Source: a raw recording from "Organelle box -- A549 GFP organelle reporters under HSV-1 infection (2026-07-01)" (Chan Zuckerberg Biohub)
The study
Live A549 human lung adenocarcinoma cells, each well carrying one GFP-tagged organelle marker, are left uninfected or given mCherry-tagged herpes simplex virus 1 (HSV-1) at MOI 3 and imaged on a spinning-disk confocal.

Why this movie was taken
It is one of 16 infected fields with this marker, all from well B4; 9 uninfected fields come from well A4. Fields of one well may overlap and are not independent replicates. It was not chosen for what it shows. Four panels of one field: top left, GFP-tagged ACTB (actin cytoskeleton), a maximum projection that may not span the cells' whole depth; top right, label-free phase, one plane; bottom left, the virus's mCherry, which fills infected cells, one plane; bottom right, Hoechst (DNA), one plane. Seven frames, at 0, 3, 6, 9, 12, 15 and 18 h after virus was added; 0.351 µm per pixel. Contrast is fixed, with gamma 0.7 on fluorescence; the brightest parts can saturate. Bleaching, drift and focus are uncorrected. Cells can move, divide or detach unseen between frames.

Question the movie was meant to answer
Do the actin signal, cell shape, nuclei and viral mCherry signal change over 18 h after virus addition, and if so when and in which cells?

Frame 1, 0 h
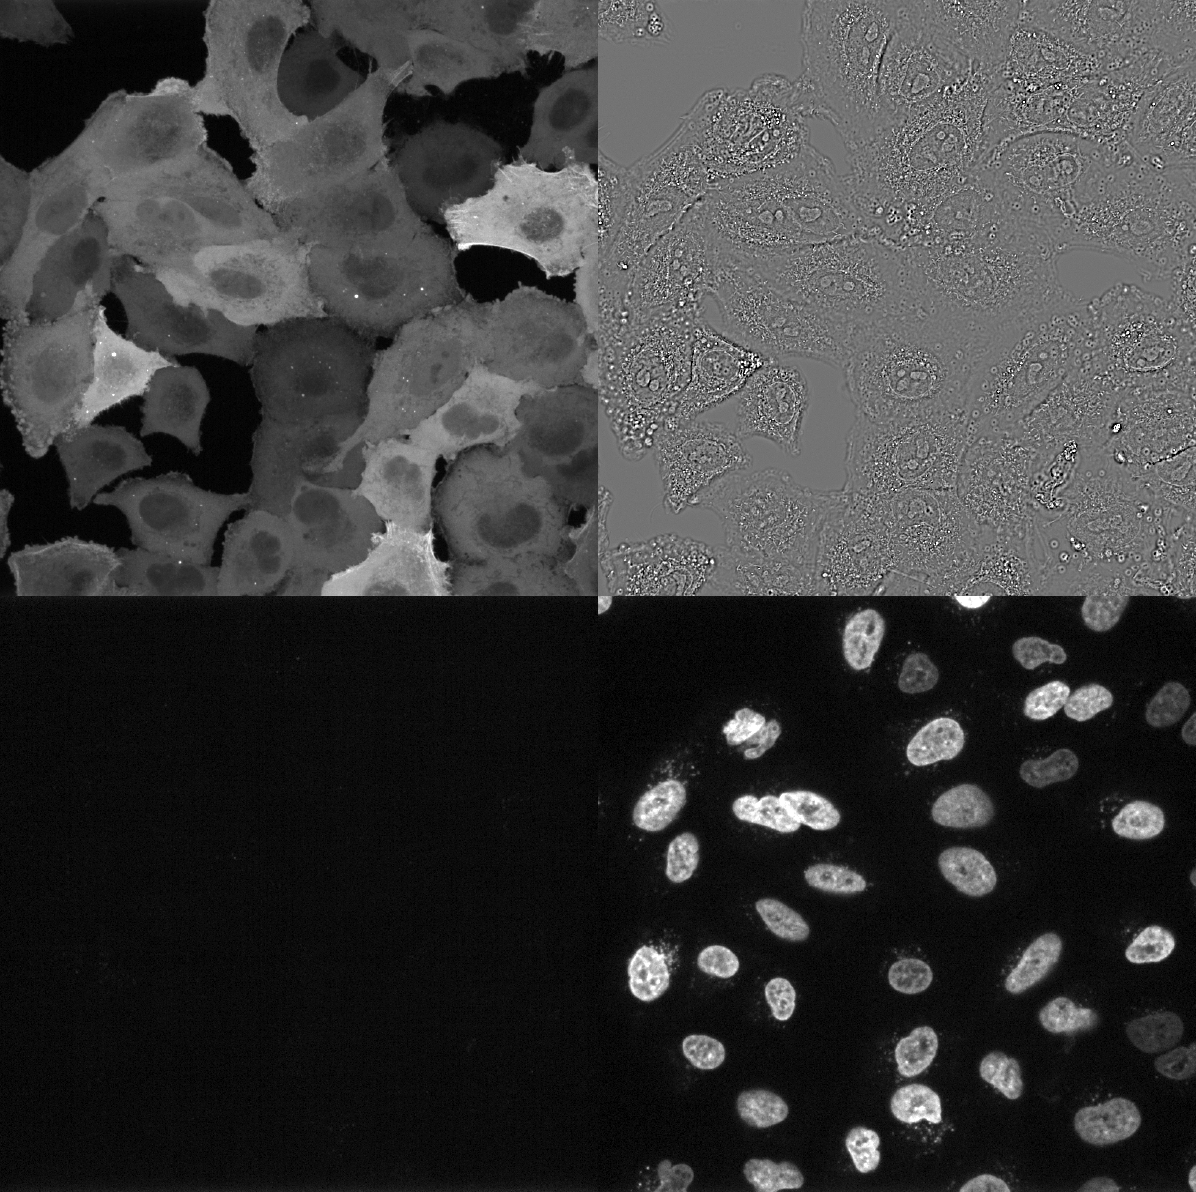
These A549 lung epithelial cells form a spread, partly confluent sheet. Actin filaments support their edges and contacts, drawing on a large cytoplasmic pool of monomers. ACTB-GFP reports both forms, and here much of it is diffuse, with dimmer nuclei and brighter ruffled or spiky margins where cells face open gaps, which suggests filament-rich protrusions. Its level differs greatly between neighbours, probably from unequal tag expression or cell thickness, so each cell is best compared with itself over time.

The experiment asks how HSV-1 alters this architecture. From other work, the virus fuses with the cell, its capsid travels along microtubules to a nuclear pore, and viral genes are expressed in sequence as DNA replicates in the nucleus, often displacing host chromatin and later rounding the cell. At MOI 3 most cells should receive virus if delivery is random, but the timing can vary.

At 0 h the cells look uninfected: mCherry is at background, as expected before viral gene expression, though this cannot exclude particles already bound. Cells are flat and adherent with clear nucleoli, and most nuclei are smooth ovals with textured chromatin. A few are lobed or overlapping, and some have Hoechst-positive specks beside them, possibly dye in endosomes or lysosomes; these features predate any detectable infection.

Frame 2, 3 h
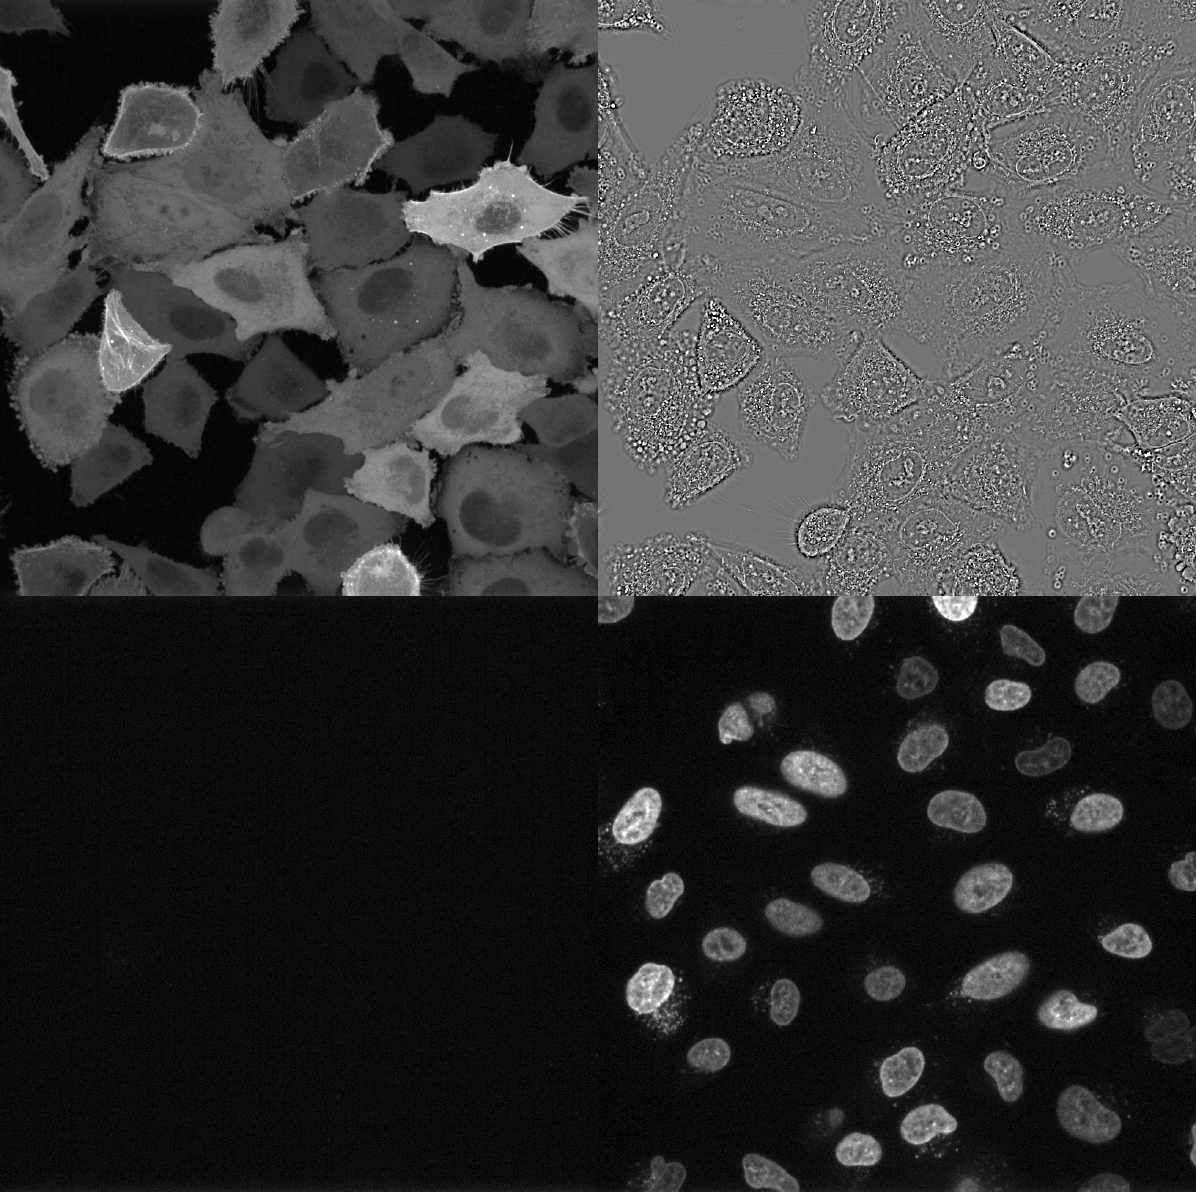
The cells are remodelling their cortex and contacts before detectable viral reporter expression. Several have retracted into more compact shapes: one at the sheet's upper-left edge has lost its broad spread and gained a sharp ACTB-GFP-rich rim, and others bear fine spikes, probably retraction fibres or filopodia. A small triangular cell, bright but mostly diffuse at 0 h, now shows distinct long actin bundles, suggesting that filaments have been assembled or gathered under tension. Many neighbours remain flat, so the response is uneven.

mCherry remains essentially at background. HSV-1 could already have entered and begun early gene expression, with the reporter still too scarce to see. Ordinary migration or division fits less well: over these 3 h three uninfected fields spread to cover 6–13 percentage points more area, while this field and two others from the infected well lost 3–5. A reaction to the inoculum itself, or a difference between wells, remains possible.

Most nuclei remain smooth and oval; overlapping ones have separated as cells moved. Many have dimmer, more even Hoechst with a fine rim. Nuclear Hoechst falls by about a third here but only 10–15% in uninfected fields, so bleaching explains just part of it; early chromatin reorganisation or focus could supply the rest.

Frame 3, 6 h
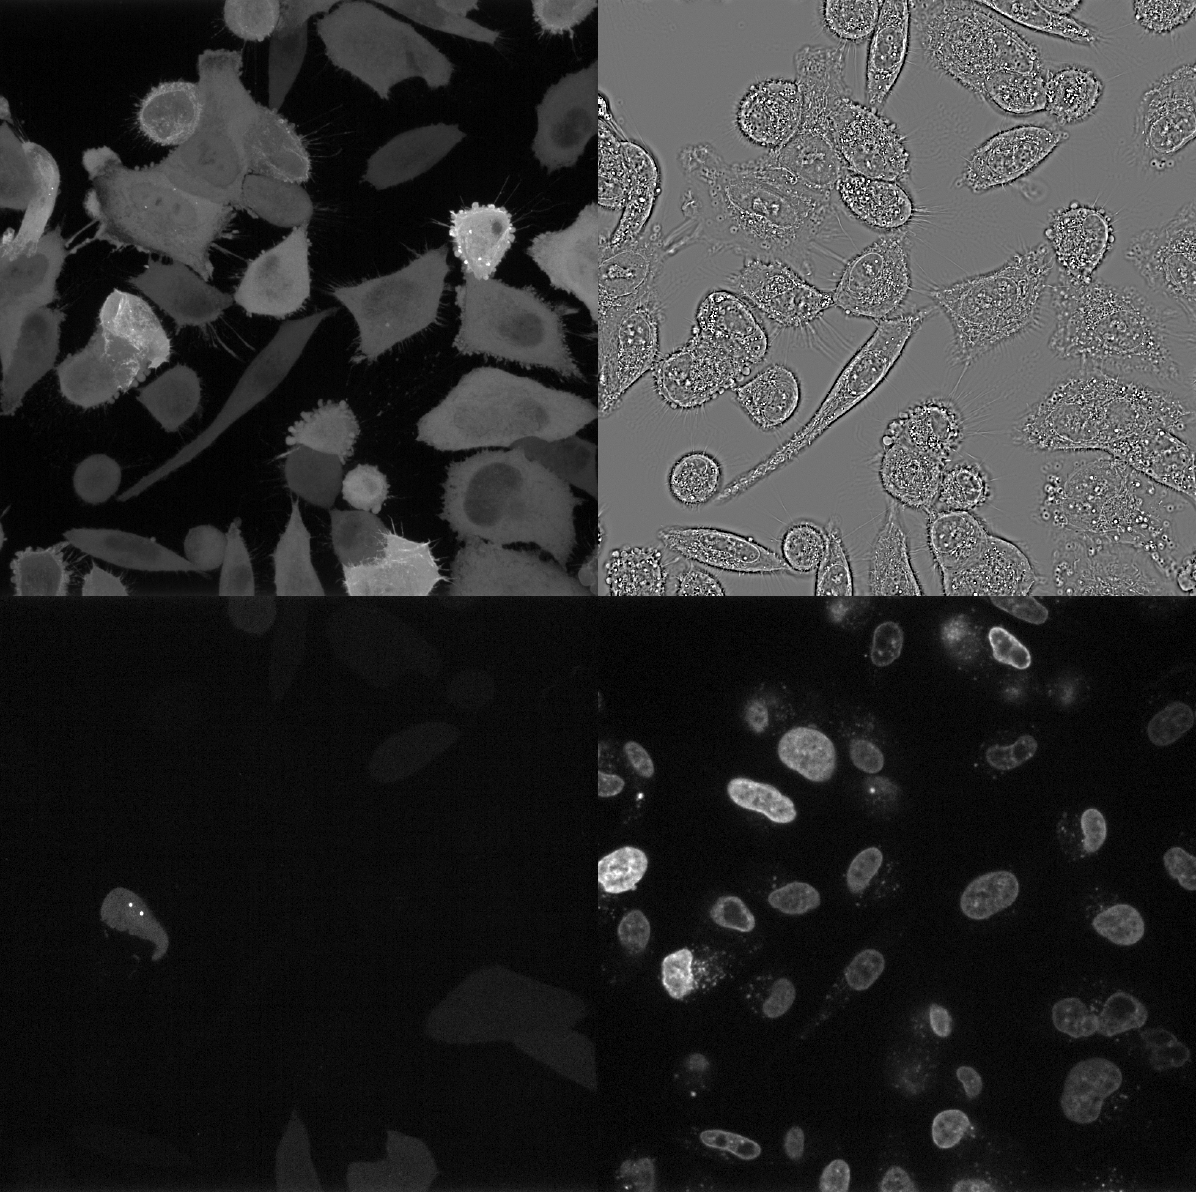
The sheet breaks apart as many cells lose contacts and pull in their edges; the area they cover falls from about 80% to 53% of the field. Some become spindles or near-spheres, leaving ACTB-GFP-containing retraction fibres that mark former attachments, while a few bleb, suggesting contractile pressure on a weakened cortex. Large cells at the lower right remain spread.

Viral mCherry is now detectable, strongest in what is probably the former triangular cell. Its long bundles have given way to a patchier actin mesh, and two mCherry puncta overlie its nucleus, where Hoechst is pushed to the rim; this fits viral replication compartments, although the puncta's identity is unknown. Several others are faintly positive. GFP bleed-through is unlikely, since the brightest blebbing ACTB-GFP cell lacks mCherry.

Shape and reporter do not match cell by cell: some rounded cells are negative and some flat ones positive. Uninfected fields imaged on the same schedule keep spreading, so a general imaging stress is an unlikely cause. Infection too early for the reporter, or a response to the inoculum, fits better. In HSV-1-infected fibroblasts, rounding came mainly once a late viral protein was visible (PMC7948757). Several nuclei are smaller and rim-enhanced, though rounding also lifts some out of focus.

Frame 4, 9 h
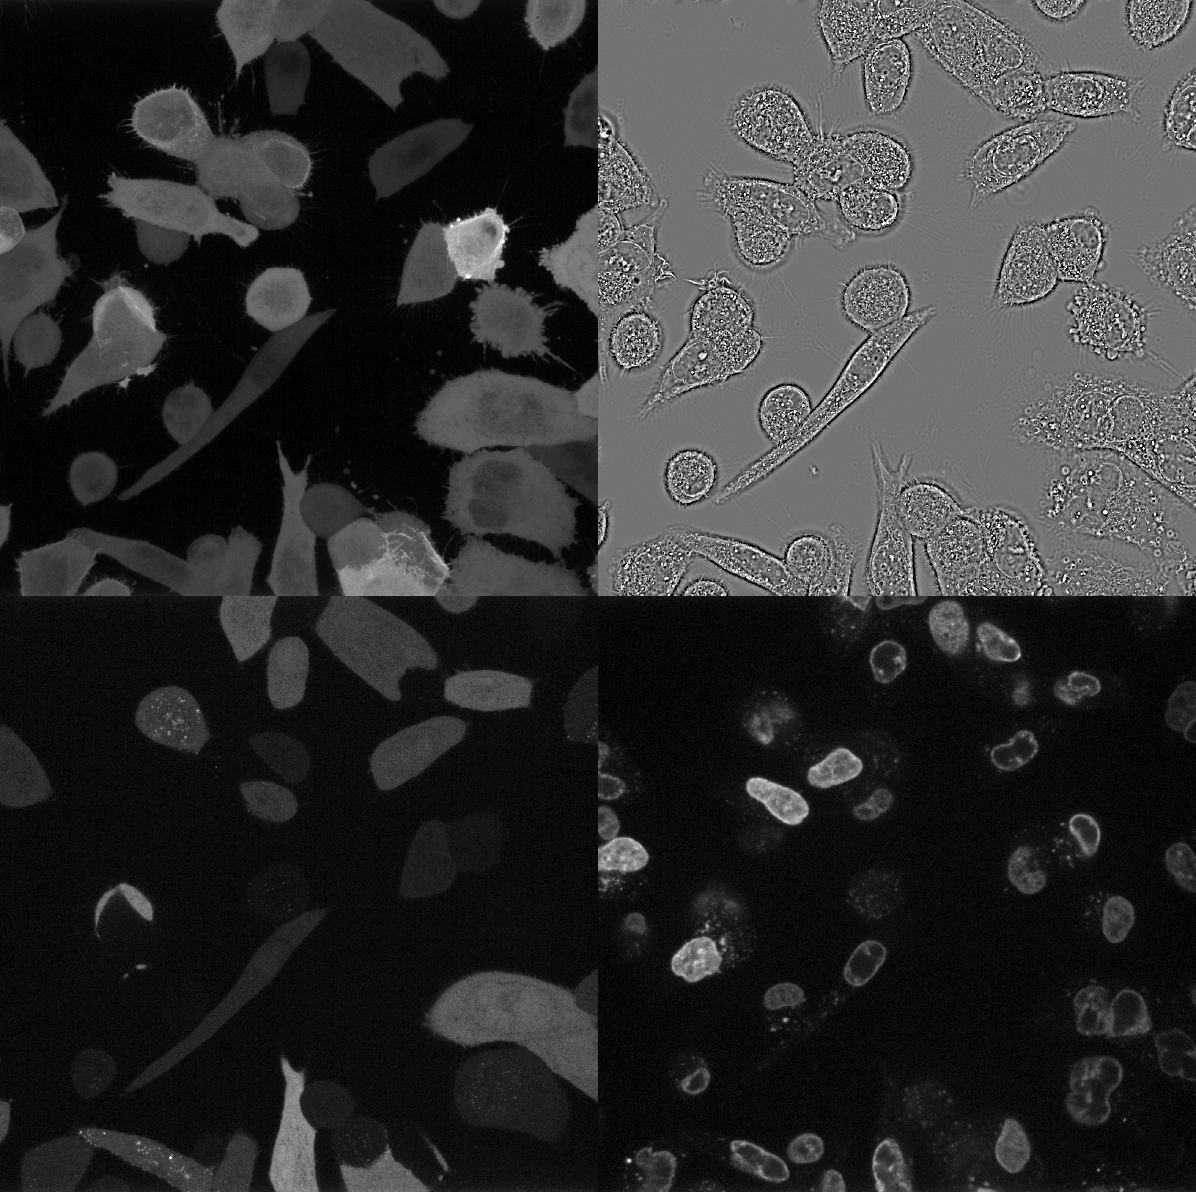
Viral gene expression now reaches a detectable level in most cells, though not in step. mCherry fills cells that were faint or negative at 6 h, including the large flat cell at the lower right, and in a few cells forms many puncta, possibly assembling virus or vesicles. The staggered onset could reflect unequal dose, delayed entry or cell state; single infected fibroblasts likewise vary in the timing and rate of viral expression (PMC6570482).

More nuclei have Hoechst confined to a thin rim around a dark interior, as expected if replication compartments displace chromatin. The long spindle cell gains this pattern along with mCherry, while keeping its shape. The bright blebbing cell, only faintly positive, already has a hollow nucleus too, so nuclear change can run ahead of the reporter. By contrast, several nuclei with the brightest, fullest Hoechst belong to cells without detectable mCherry, possibly uninfected or delayed.

Retraction goes on, with cells now covering only about 43% of the field, yet it still does not follow the reporter. One mCherry-negative cell at the right shrinks and grows bleb-like projections, while the bright cell loses most blebs. The first strong positive curves around a negative neighbour, and a bright cell at the lower edge shows fine actin bundles despite mCherry.

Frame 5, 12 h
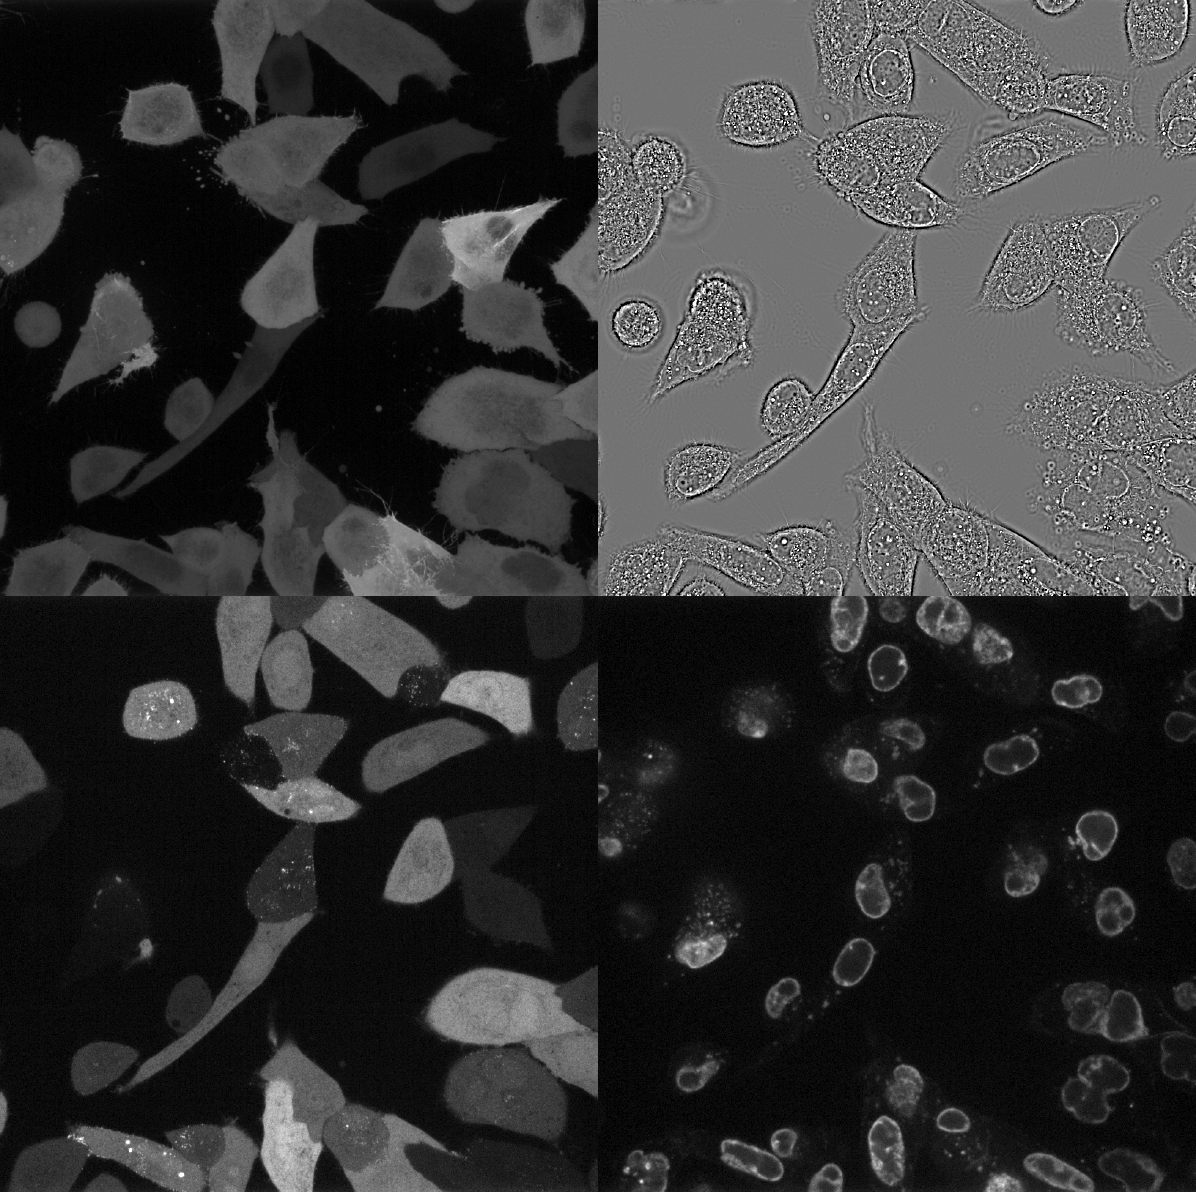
Infected cells keep accumulating viral protein, yet many that had rounded are spreading again, so the rounding was reversible rather than terminal cytopathic collapse. The sphere above the spindle becomes a teardrop, the upper cluster flattens into angular cells, and the bright ACTB-GFP cell becomes triangular with fine protrusions. The sheet itself does not recover: cells cover about 46% of the field against 43% at 9 h and 84% at the start, while uninfected fields are by now almost confluent. Actin-driven protrusion and adhesion evidently still work, probably as an infection- or inoculum-linked contraction relaxes.

mCherry rises in most positive cells, including the spindle, and puncta appear or brighten in several, perhaps virus assembly sites or endosomes. Nuclear change does not scale with it: the triangular cell and its formerly bleb-covered neighbour are only faint, yet the first nucleus is still a hollow Hoechst rim and the second now holds several dark compartments, suggesting replication despite little reporter.

The first strong positive has lost its mCherry crescent, leaving a small fragment beside its neighbour, on which a rounded dome still sits; it may have broken up or left the imaged plane. Two mCherry-negative cells near the upper cluster are no longer in place, having moved away or detached.

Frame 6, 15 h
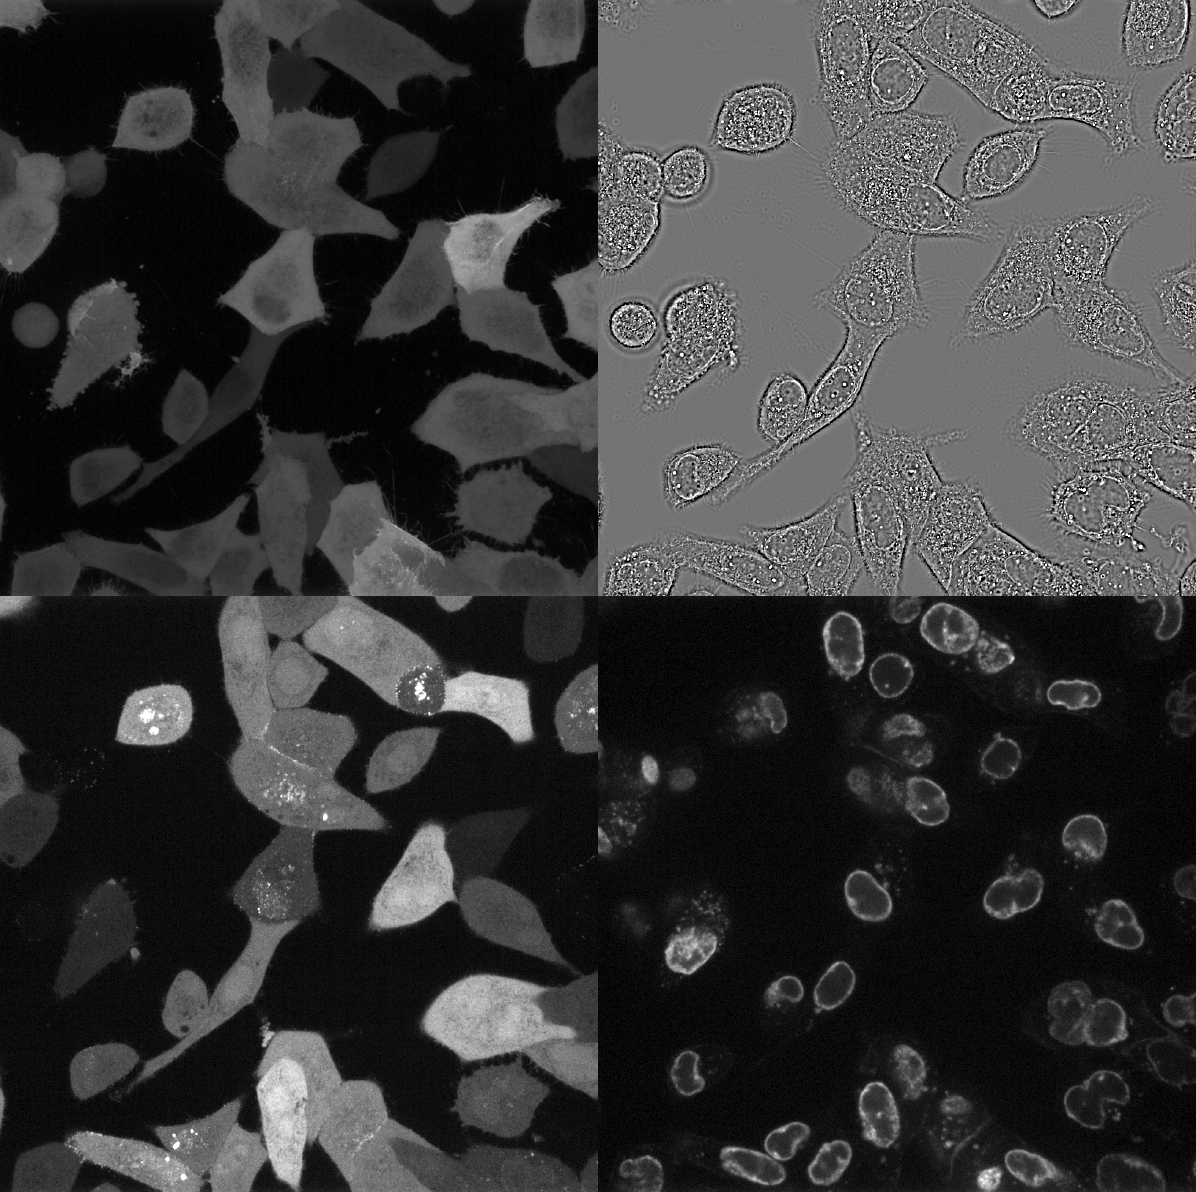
Infected cells are now concentrating part of their mCherry into discrete sites. Bright puncta gather beside nuclei in the upper isolated cell and the two-nucleus central cell, whereas in the cell just below it most now overlie the nucleus, having been mainly cytoplasmic at 12 h. In a small, otherwise dim cell, puncta also outline the margin, and another row marks a central cell-cell border. If the tag is on a structural protein, this fits virion assembly in the nucleus and in Golgi or endosomal membranes, and sorting to contacts for spread; taken-up particles could also explain the small cell.

Below that border, the dim left cell and bright lower cell of 12 h now share one nearly even, intermediate mCherry level over two nuclei, with no clear boundary. The bright cell falls by about a quarter as the dim one rises about tenfold, which suggests fusion and mixing of their cytoplasm, although overlap or rapid expression is possible.

Hoechst is a thin rim in more nuclei, and the left ragged cell gains faint mCherry while its chromatin stays fuller. Actin responses still diverge: the central cluster stays spread, while the lens-shaped cell and the vesicle-rich lower-right cell contract, the latter leaving retraction fibres.

